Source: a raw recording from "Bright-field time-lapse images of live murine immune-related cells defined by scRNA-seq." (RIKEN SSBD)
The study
The depositors filmed single live mouse cells, then isolated each with an automated cell picker and profiled it by single-cell RNA sequencing, which gave its type. One set covers three cell lines (T cell, leukemia, hematopoietic progenitor), the other primary blood CD4+ T, CD8+ T and B cells.

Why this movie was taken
It is one of many recordings pairing a cell's appearance over time with a sequencing-based identity; it was not chosen for any event. This cell was assigned to the leukemia line; the three lines were apparently imaged as a mixture (inferred from the file name). Greyscale bright field, one focal plane, Nikon Ti2-E inverted microscope, 20x objective. There is no fluorescent marker; brightness is optical contrast and depends on focus. 30 frames, 1 min apart, 0 to 29 min, none dropped or averaged. The field is 32 x 32 µm, enlarged 4x (0.08 µm per pixel as shown), with fixed contrast. The crop appears re-centred on the cell in each frame, so travel across the dish cannot be read. No treatment or control is recorded; medium, temperature and substrate are unknown.

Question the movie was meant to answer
What do the shape, outline and internal texture of this cell look like over 29 minutes, and do they change?

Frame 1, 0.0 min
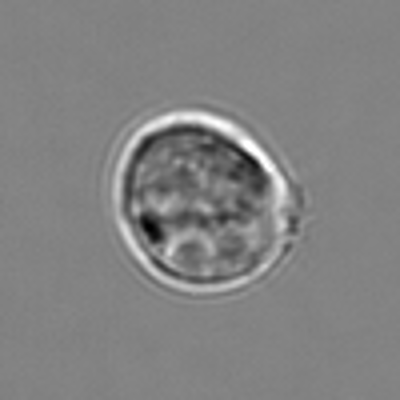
This is a single living mouse leukemia cell, a blood-lineage cell that normally grows in suspension. In such cells a thin actin-myosin cortex under the membrane pulls the surface toward a sphere. Local weakening of the cortex, or its detachment from the membrane, allows blebs, while actin polymerisation pushes out ruffles or protrusions. Inside, a large nucleus typically leaves limited cytoplasm for mitochondria, vesicles and lipid droplets. Nothing is labelled, so contrast comes from refractive index and focus. The recording asks whether outline and texture stay stable over 29 minutes in a cell later identified by its RNA; no perturbation is recorded.

The cell now looks intact and mostly rounded, about 14 µm across, with a sharp, continuous boundary over most of its circumference. It is not fully symmetric: one flank is flattened and leads to a blunt corner carrying a small, irregular fringe, probably a ruffle or small bleb, though attached debris is possible. The interior is coarsely textured, with one very dense body near the opposite edge, perhaps a lipid droplet or granule. Two rounded, pale-rimmed structures about 3–4 µm wide lie near it, possibly vacuoles or nuclear features. The nuclear border cannot be traced confidently, and one frame cannot tell whether the corner is advancing or retracting.

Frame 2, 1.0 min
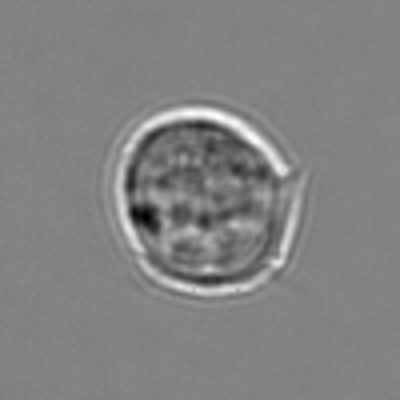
The cell has remodelled its blunt corner within a minute. The small irregular fringe has given way to a broad, clear flap spanning about 7 µm of that flank and standing roughly 1–2 µm off the granular body. Its nearly straight outer edge, held between two sharp corners, suits a thin actin-supported sheet or ruffle better than a simple bleb, which pressure would normally round out. A bleb seen edge-on or a fold of membrane remains possible without an actin label. A dark arc inside the flap continues the body's curve, so organelles appear to be excluded from it. This makes attached debris a less likely explanation for the earlier fringe.

The rest of the cell keeps its size and rounded form, apart from a slight notch in the boundary near the dense body. That body has shifted about 1 µm, closer to the edge, and the pale-rimmed structures have lost their clear outlines. Organelle movement, slight cell rotation or a focus change could explain this.

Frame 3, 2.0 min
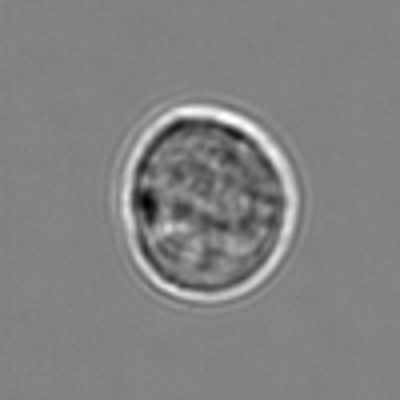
The cell has lost its flap within a minute and regained a smooth, closed outline, slightly longer (about 15 µm) than wide (about 13 µm). Both sharp corners and the small notch near the dense body have gone. Granular cytoplasm now reaches close to the boundary on the former flap side, and the distance from there to the dense body is only slightly less than it was to the flap's outer edge. This suggests the clear space was at least partly refilled with cytoplasm, not simply withdrawn. Cortical tension probably rounded the surface as any actin supporting the flap disassembled. In other cells, both ruffles and blebs can resolve this quickly, so its loss does not settle which it was; rotation could also have hidden it.

The cell's contents have meanwhile turned together by about 20° clockwise as viewed. That turn carries the dense body about 1 µm along the rim and leaves most of the finer texture in the same arrangement around it, so this is probably a roll of the whole cell, not a reshuffling of organelles. The intact boundary and similar overall size argue against rupture or gross swelling.

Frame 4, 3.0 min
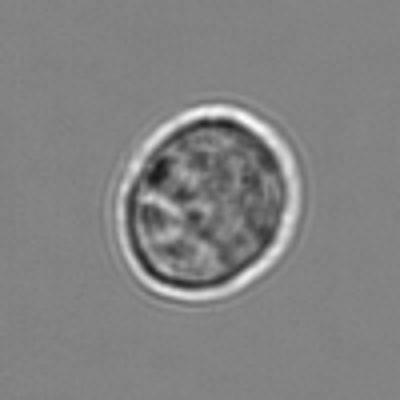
The cell, or at least its contents as a unit, probably turned by about 30° clockwise as viewed, with no new protrusion. The dense body has moved nearly 3 µm along the edge, and the dark spot inward of it and the pale patch beside it have shifted in the same sense, keeping roughly their spacing. Independently transported organelles would not normally keep formation like this, so rotation now explains most of the displacement. The slightly elongated outline tilts the same way, which favours a whole-cell roll. A loosely attached, near-spherical cell could be turned by fluid movement or its own cortical activity; the movie cannot separate these.

Some change goes beyond turning: the pale patch has sharpened into a curved band, perhaps the edge of a nuclear fold or vacuole brought into focus by slight tilt. One flank is flatter, and the rim is faintly indented near the dense body, suggesting modest cortical reshaping. The boundary remains continuous and cell size is similar.

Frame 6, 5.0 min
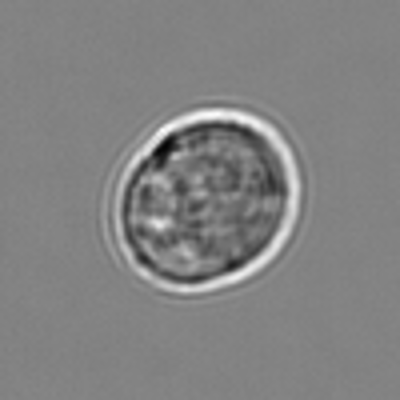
The cell keeps rolling clockwise, but unevenly. Over the first minute its contents barely turn, while the dense body moves nearly 1 µm outward to the rim. In the second minute, the dense body, the dark, pale-rimmed compartment beside it and a dark rim patch on the far side all advance by roughly 13–20°. Contents on both flanks turning together strengthens the case for whole-cell rotation, which probably comes in steps.

The dense body now lies flattened along the boundary, spread over about 2 µm beneath a shallow dent. A cortical fold or contracted patch would fit this better than the rigid granule suggested earlier, though a soft inclusion or roll-induced change of view remains possible. The curved pale band has broken into separate patches, probably because tilt carried it out of focus.

The outline flattened briefly on one side midway, then rounded again. The cell remains similar in size and unbroken, consistent with an active or passively rolling but intact cortex.

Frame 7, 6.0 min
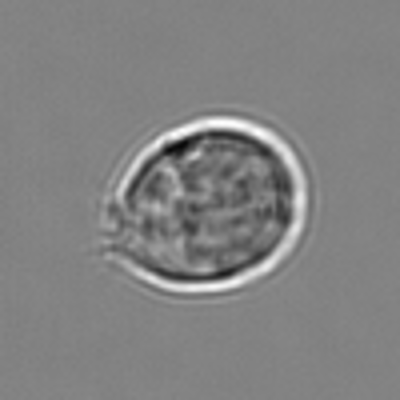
The cell has broken its smooth outline again, pushing out a small ragged fringe about 4–5 µm wide and 1–2 µm long within a minute. The adjoining flanks now converge on it, giving the cell a blunt teardrop shape. Its uneven, finger-like edge suits actin-driven ruffling better than a single rounded bleb, though clustered small blebs remain possible. The fringe lies roughly a quarter-turn from the dense body, whereas the first was nearly opposite it. If the dense body marks a fixed place, the cortex can protrude from more than one site. The rim is hard to trace there, probably because the protrusion is thin, and the similar size and retained granular contents argue against rupture.

The clockwise roll continues: the pale-rimmed compartment and far-rim patch advance by about 20°, the dense body by only 10–15°. That mismatch suggests tilt or some internal deformation. The dense body still lies flattened beneath the rim, and a curved pale band has reappeared around the compartment, supporting a feature moving through focus.

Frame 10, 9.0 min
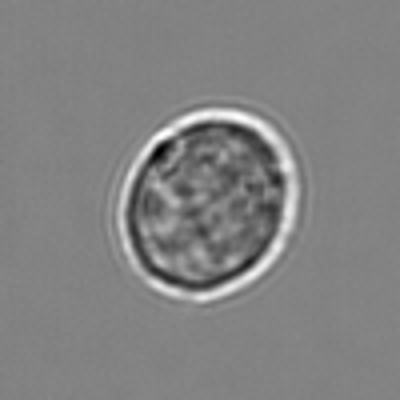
The cell first folds up its ragged protrusion, then absorbs or hides it. At 7 min the fringe narrows into a pleated, pointed flap, with a pale crease running about 2–3 µm in over the body. That suits a membrane sheet buckling as its actin support remodels, and makes a simple round bleb less likely. By 8 min only a stub remains, and by 9 min the rim is smooth, at roughly 15 by 13 µm. As with the first flap, rotation could have hidden part of it.

The roll pauses while the flap collapses, then reverses. Through 8 min the contents turn by no more than a few degrees, although the dense body creeps about 15° further clockwise along the rim, so it can move a little relative to the rest of the cell. In the last minute the contents, the dense body and the long axis all swing back about 30–35° counterclockwise, supporting whole-cell rotation. A reversal argues against steady one-way flow as the cause; the cell may be rocking on a weak attachment, possibly pulled by the retracting flap. The dense body faded and returned, probably through focus.

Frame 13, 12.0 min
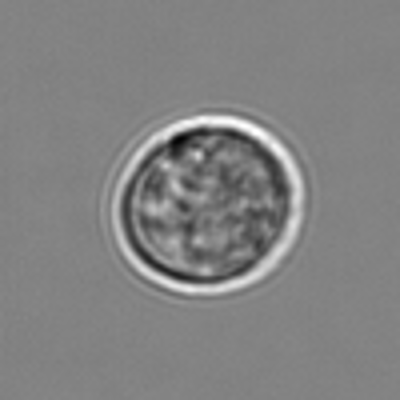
The cell spends these three minutes in a quieter phase, rounding up without sending out another protrusion. The blunt corner and straight flank left where the last flap disappeared smooth into an even curve, as expected if cortical tension evens out once local actin activity subsides. The outline goes from about 15.1 by 13.0 to 14.7 by 13.4 µm, so the cell becomes rounder with no sign of swelling or shrinkage.

It does not stop rolling. The contents hold still for the first minute, then turn roughly 25° clockwise over two minutes; the dense body, the compartment beside it and the long axis all turn the same way, so this is again mostly whole-cell movement. Rolling therefore goes on without any visible protrusion to drive it.

The dense body keeps changing form: compact beside a shallow dent at 10 min, flattened under the rim at 11 min with a short crease running inward next to it, then blurred. The dent and crease favour a cortical fold or contracted patch, though an inclusion viewed from changing angles still fits. The finer texture shifts but stays granular.

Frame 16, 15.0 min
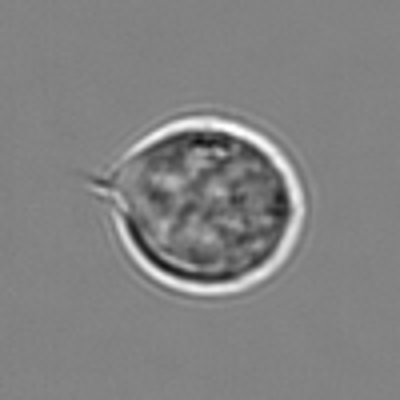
The cell ends its quiet phase and protrudes again, the third such episode. It keeps a rounded outline at 13 min, bears a small fringe about 1 µm long by 14 min, and a minute later tapers into a teardrop with a narrow spike 2–3 µm long. Granules are sparse at the spike's base, as beneath the first flap, which suggests an actin-rich zone excluding organelles. The spike's paired thin edges could be a folded sheet seen edge-on or a bundle of slender extensions; a simple round bleb fits poorly. The conical shoulder could also mean that an attached tip is pulling on the cortex, but re-centring hides whether the cell moved away from it.

The contents barely turn at first, then the dense body swings about 20° clockwise in the last minute and a dark patch on the opposite flank perhaps 35°. The protrusion shifts the opposite way, widening its separation from the dense body from roughly 30° to 80°. Whole-cell roll therefore cannot explain its position alone: either its base moved along the cortex or the spike is a new protrusion.

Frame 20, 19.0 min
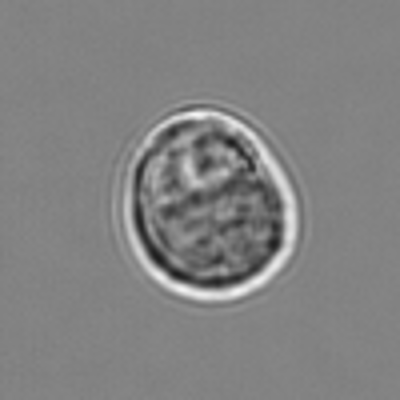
The cell loses its spike within one minute, then slightly reshapes a different part of its surface, over the dense body. It is closed and nearly smooth by 16 min, and its contents barely turn until 18 min. During this pause the dense body shrinks to a small streak lying almost 2 µm below the rim at 16 and 17 min, deeper than before. At 18 min the rim above it lifts by only about 0.3–0.4 µm, and the dark material spreads into an arc about 4 µm long. At 19 min the arc lies roughly 1–1.5 µm inside the rim, with few granules between. A shallow bleb over a denser cortex could do this, but the lift is close to the finest detail the images can show, and the gap was there before it, so a tilted view of a fold or inclusion fits as well.

In the last minute the arc, the compartment with its L-shaped pale border and a dark patch on the far flank all turn about 35° clockwise, so the whole cell probably rolled. It is now egg-shaped, about 15 by 13 µm, still unbroken and without net swelling. The egg's narrow pole lies beside the arc, not over it.

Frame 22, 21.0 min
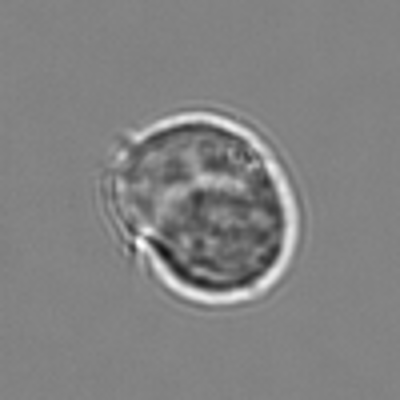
The cell starts a fourth fringe- or flap-like protrusion and spreads it wide within two minutes. A flank that was smooth at 19 min carries a pleated fringe about 3 µm long at 20 min. By 21 min this has opened into a lower, clear-edged flap about 8 µm across, resembling the first one. Folding before spreading suits an actin-driven ruffle that flattens as it widens, though a change in tilt could contribute. The body narrows toward it, and at one corner the rim pinches beside a concave flank, perhaps where contractile cortex meets the slack sheet. Pale, sparsely granular cytoplasm now lies behind the edge.

The contents turn only about 10° over the two minutes, so rolling alone cannot account for this protrusion, roughly 105–120° from the dense body. The flank over that body flattens as the cell narrows. The dense arc becomes compact, then a speckled patch about 2–3 µm across. The speckle alternates at the scale of the camera's own sampling (about 0.3 µm), so it cannot be read as vesicles or wrinkles. A compact granule in another leukemia cell of this dataset looks dark, ringed or speckled by turns, so an inclusion passing through focus remains as likely as folded cortex.

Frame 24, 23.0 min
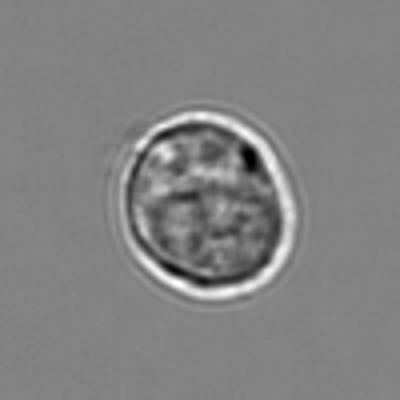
The cell shifts its active edge along the cortex, then draws it in. By 22 min the pinched corner has gone, its concave flank has straightened, and a flat, thin front about 9 µm long, frayed at both corners, faces roughly 45° clockwise of the earlier flap. The pale internal band barely turns, so the active site moved along the cortex and was not carried there by a roll. Ruffles are known to travel around the edge of crawling cells [PMC6705860], but with one view a minute a second patch of actin assembly, starting as the first retracts, would look the same. By 23 min the outline has closed at about 15 by 13 µm, with only a faint remnant outside the rim, again consistent with rapid recoil under cortical tension.

At the peak, the pale band curves around a granular domain about 9 µm wide set away from the protrusion. This is probably the nucleus, with cytoplasm gathered on the protruding side.

The dense body becomes a uniform 4 µm crescent, then a compact 2–2.5 µm spot. It could be a cortical fold or an inclusion seen at changing angles and focus.

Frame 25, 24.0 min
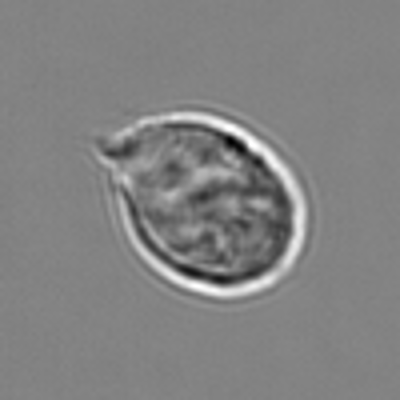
The cell protrudes again on the side where it drew in its front a minute ago, pulling that side into a blunt cone tipped by a narrow, cup-like projection about 2–3 µm long. It emerges beside the faint remnant seen outside the rim at 23 min, so the earlier front may have collapsed or left focus while its site stayed active. The forked tip and pale, sparsely granular base resemble the 15 min spike, favouring a folded, actin-supported sheet over a round bleb.

The body lengthens to about 16 µm and narrows slightly, to between 12 and 13 µm, suggesting redistributed volume rather than swelling. Polarised cortical contraction or an attached tip pulling on the cell could each do this.

The dense body, inner dark band and far-rim patch turn roughly 10–20° counterclockwise, another modest rocking reversal. The dense body also flattens into uneven beads along the rim, which could mean that it deforms or that tilt and focus have changed its image.

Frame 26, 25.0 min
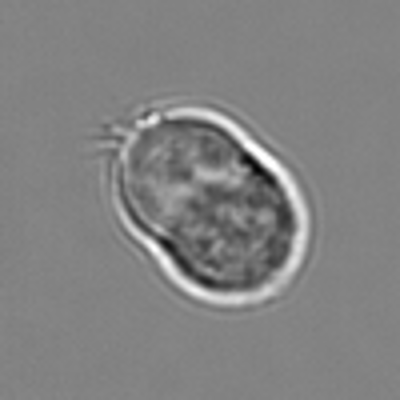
The cell now changes its whole shape, not just one edge: it pinches into two unequal lobes, about 17 µm long and 11–12 µm wide, with shallow dents facing each other across a waist. Contraction of a cortical band there could squeeze cytoplasm into the protruding side, where a broad, finely textured, pale lobe has replaced the cone. The coarser domain, probably the nucleus, lies mainly in the other lobe. Leukocytes moving through confined spaces form similar constrictions. The first sign of division is possible, but I see no separated chromosome masses.

The cup-like tip has gone, leaving two or three hair-like lines, 2–3 µm long, and a few beads on the rim. These could be filopodia or retraction fibres, which would suit the attached tip suggested earlier, although the finest lines may be partly optical.

The dense body lies flattened beneath one dent, another point for contracted cortex, but a dent also darkens the rim optically. It moves about 20–25° clockwise around the rim while the inner pattern turns less than 10°, so the cell is mainly deforming, not rolling, and the dense body follows the reshaped cortex more than the nucleus.

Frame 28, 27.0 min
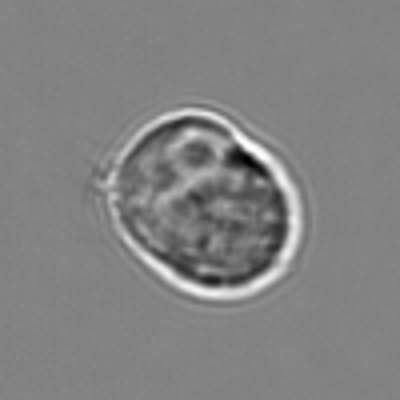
The cell releases its waist rather than dividing, making the first sign of division I raised at 25 min unlikely. At 26 min the constriction is lopsided, with a sharp notch beside the dense body and a much shallower dent opposite. The protruding lobe has opened into a ragged, thin front about 10 µm wide, and the body's curve continues as a dark arc inside it. By 27 min the front has collapsed to a 1–2 µm fringe and only a shallow dent remains, so the constriction and the protrusion subside together. Local contraction could have been pushing cytoplasm forward while actin spread the edge, but the 1 and 15 min protrusions grew from bodies without a waist, so contraction of this kind is at most a helper.

The contents turn about 10° counterclockwise in the first minute and then hold still, while the active site shifts about 20–25° the same way, so part of that shift is cortical remodelling, not rolling. A pale-rimmed compartment about 4 µm across has sharpened beside the dense body, and a continuous pale band borders the probable nucleus. Both were faintly present before, so a focus change is likelier than new structures. The dense body thickens beneath the remaining dent.

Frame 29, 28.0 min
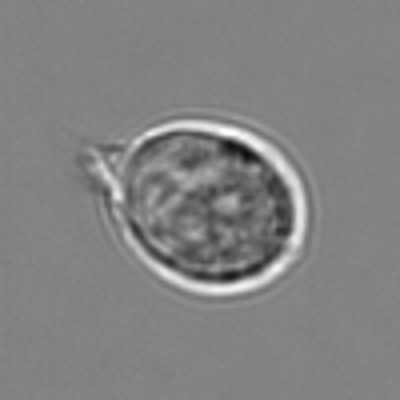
The cell regrows its collapsed fringe into a triangular flap within a minute, reusing the same side of the cortex. The flap stands about 3–4 µm off the body on a base about 4 µm wide. Its two thin edges, one nearly straight and over 4 µm long, enclose a clear space, which suits a folded, actin-supported sheet better than a round bleb. The rim continues behind it, so organelles stay out.

The cell has meanwhile smoothed away its last dent and returned to an oval of about 15 by 13 µm. As with the earliest protrusions, it can push out a flap without a visible waist.

The dense body still lies flattened beneath the now smooth rim, so the dent alone did not create its darkness. It, the far-rim patch and a small rim kink turn roughly 10–15° counterclockwise, whereas the flap shifts slightly the other way, so the roll did not carry it. The pale-rimmed compartment and nuclear band have blurred, probably through tilt or focus.

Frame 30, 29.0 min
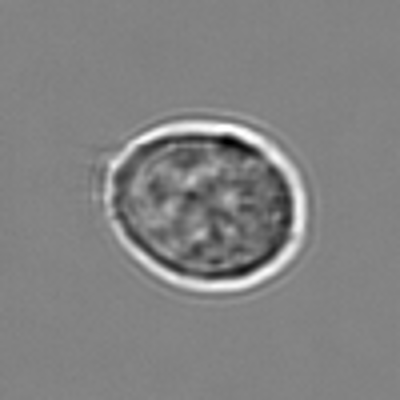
The cell collapses or folds back its last flap within a minute, once more faster than we can follow. A blunt, flattened facet about 3–4 µm long remains, with only faint lines outside it, perhaps a thin remnant or optical fringe. The rim there is continuous and bulges slightly, lengthening the body to about 16 µm. Behind it lies a granule-poor crescent 1–2 µm wide, bounded inward by a pale arc. This arc runs parallel to the rim and outside the pale-rimmed compartment, too far out to be the band that bordered the probable nucleus at 27 min. Similar pale lines follow the rim in earlier rounded frames, so it may be partly an optical fringe, with the edge of the organelle-rich cytoplasm behind the facet. Cytoplasm has probably filled part of the former flap base, though tilt could contribute.

The dense body, still flattened beneath the rim, the rim kink and far-rim patch turn about 5–10° counterclockwise. The facet shifts similarly, so this time rolling may carry the site.

Over 29 minutes, this cell kept an intact boundary and similar overall size while repeatedly protruding, rounding and rocking. That makes it a live cell with a busy cortex, but does not show that this behaviour is specific to leukemia cells.

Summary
This leukemia cell's surface probably reflects a contest between cortical actomyosin, which pulls it round, and local actin assembly, which pushes out thin sheets; neither is labelled. The cell was about 14 µm long at the start, with a fringe that became a flap at 1 min and was gone by 2 min. Further protrusions appeared at 6–8, 14–15 and 20–22 min, separated by rounder phases, the quietest at 9–13 min. At 18 min the rim over the dense body lifted slightly, by about 0.3–0.4 µm, too little to identify as a bleb.

From 24 min the cell stayed almost continuously active on one side: a cone, a two-lobed shape with a waist at 25 min, a ragged front at 26 min and another flap at 28 min, reduced to a blunt facet at 29 min. The waist relaxed without division. The contents turned together in steps, some of 20–36° within a minute and others near zero, mostly clockwise early on but with reversals, the largest about 30° at 8–9 min. This is probably whole-cell rolling. The boundary stayed intact, and projected area stayed within about 8% of its average, without obvious net swelling.

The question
The cell keeps its overall size and returns to an oval of about 15 by 13 µm, but its outline changes repeatedly, often within a minute. It is nearly smooth at 5 min, spiked at 15 min, conical at 24 min, waisted at 25 min and oval with a blunt facet at 29 min. Its interior stays granular. Much of its texture survives from one minute to the next once the roll is allowed for, with a persistent dense body near or beneath the rim, while finer features appear and blur.

The movie answers clearly for outline, but only partly for texture, because tilt and focus can mimic rearrangement in one plane. It cannot show volume or migration. Three other leukemia cells in the dataset also push out thin fringes and sheets repeatedly, so that behaviour is shared. Each of them, however, carries a tail-like stalk in nearly every frame, which this rounder cell lacks. Four cells cannot define the line.

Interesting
1. The active side may be a fixed part of the cell. Most protrusions lie about 80–120° from the dense body; exceptions are the first (140–160°) and the onset at 14 min (about 30°). Once the roll is undone, all five episodes fall within a sector of roughly 120° of the cell. But all except the first also face the same side of the image, so a cue fixed in the dish, such as an attachment, is an alternative. Confidence is low, since the first episode alone separates the two and roll errors add up. Three-dimensional F-actin imaging with a fixed surface mark, while the cell is turned, would test it.

2. The dense body persists but appears compact, flattened or arc-shaped. It could be a contracted cortical patch or an inclusion. Its changes need not mean real deformation: a compact granule in another leukemia cell also looks dark, ringed or speckled by turns. A progenitor cell contains a dark body too, so it is no leukemia mark. Live myosin, lipid-droplet and lysosome labels, with z-stacks, would separate these.

3. The waist at 25 min preceded the broad front at 26 min, but the protrusions at 1, 15 and 28 min formed without one. Contraction might assist some protrusions without being required. Confidence is low from one episode. Faster imaging of actin and myosin, with acute myosin II or Arp2/3 inhibition and untreated controls across many cells, would test this.

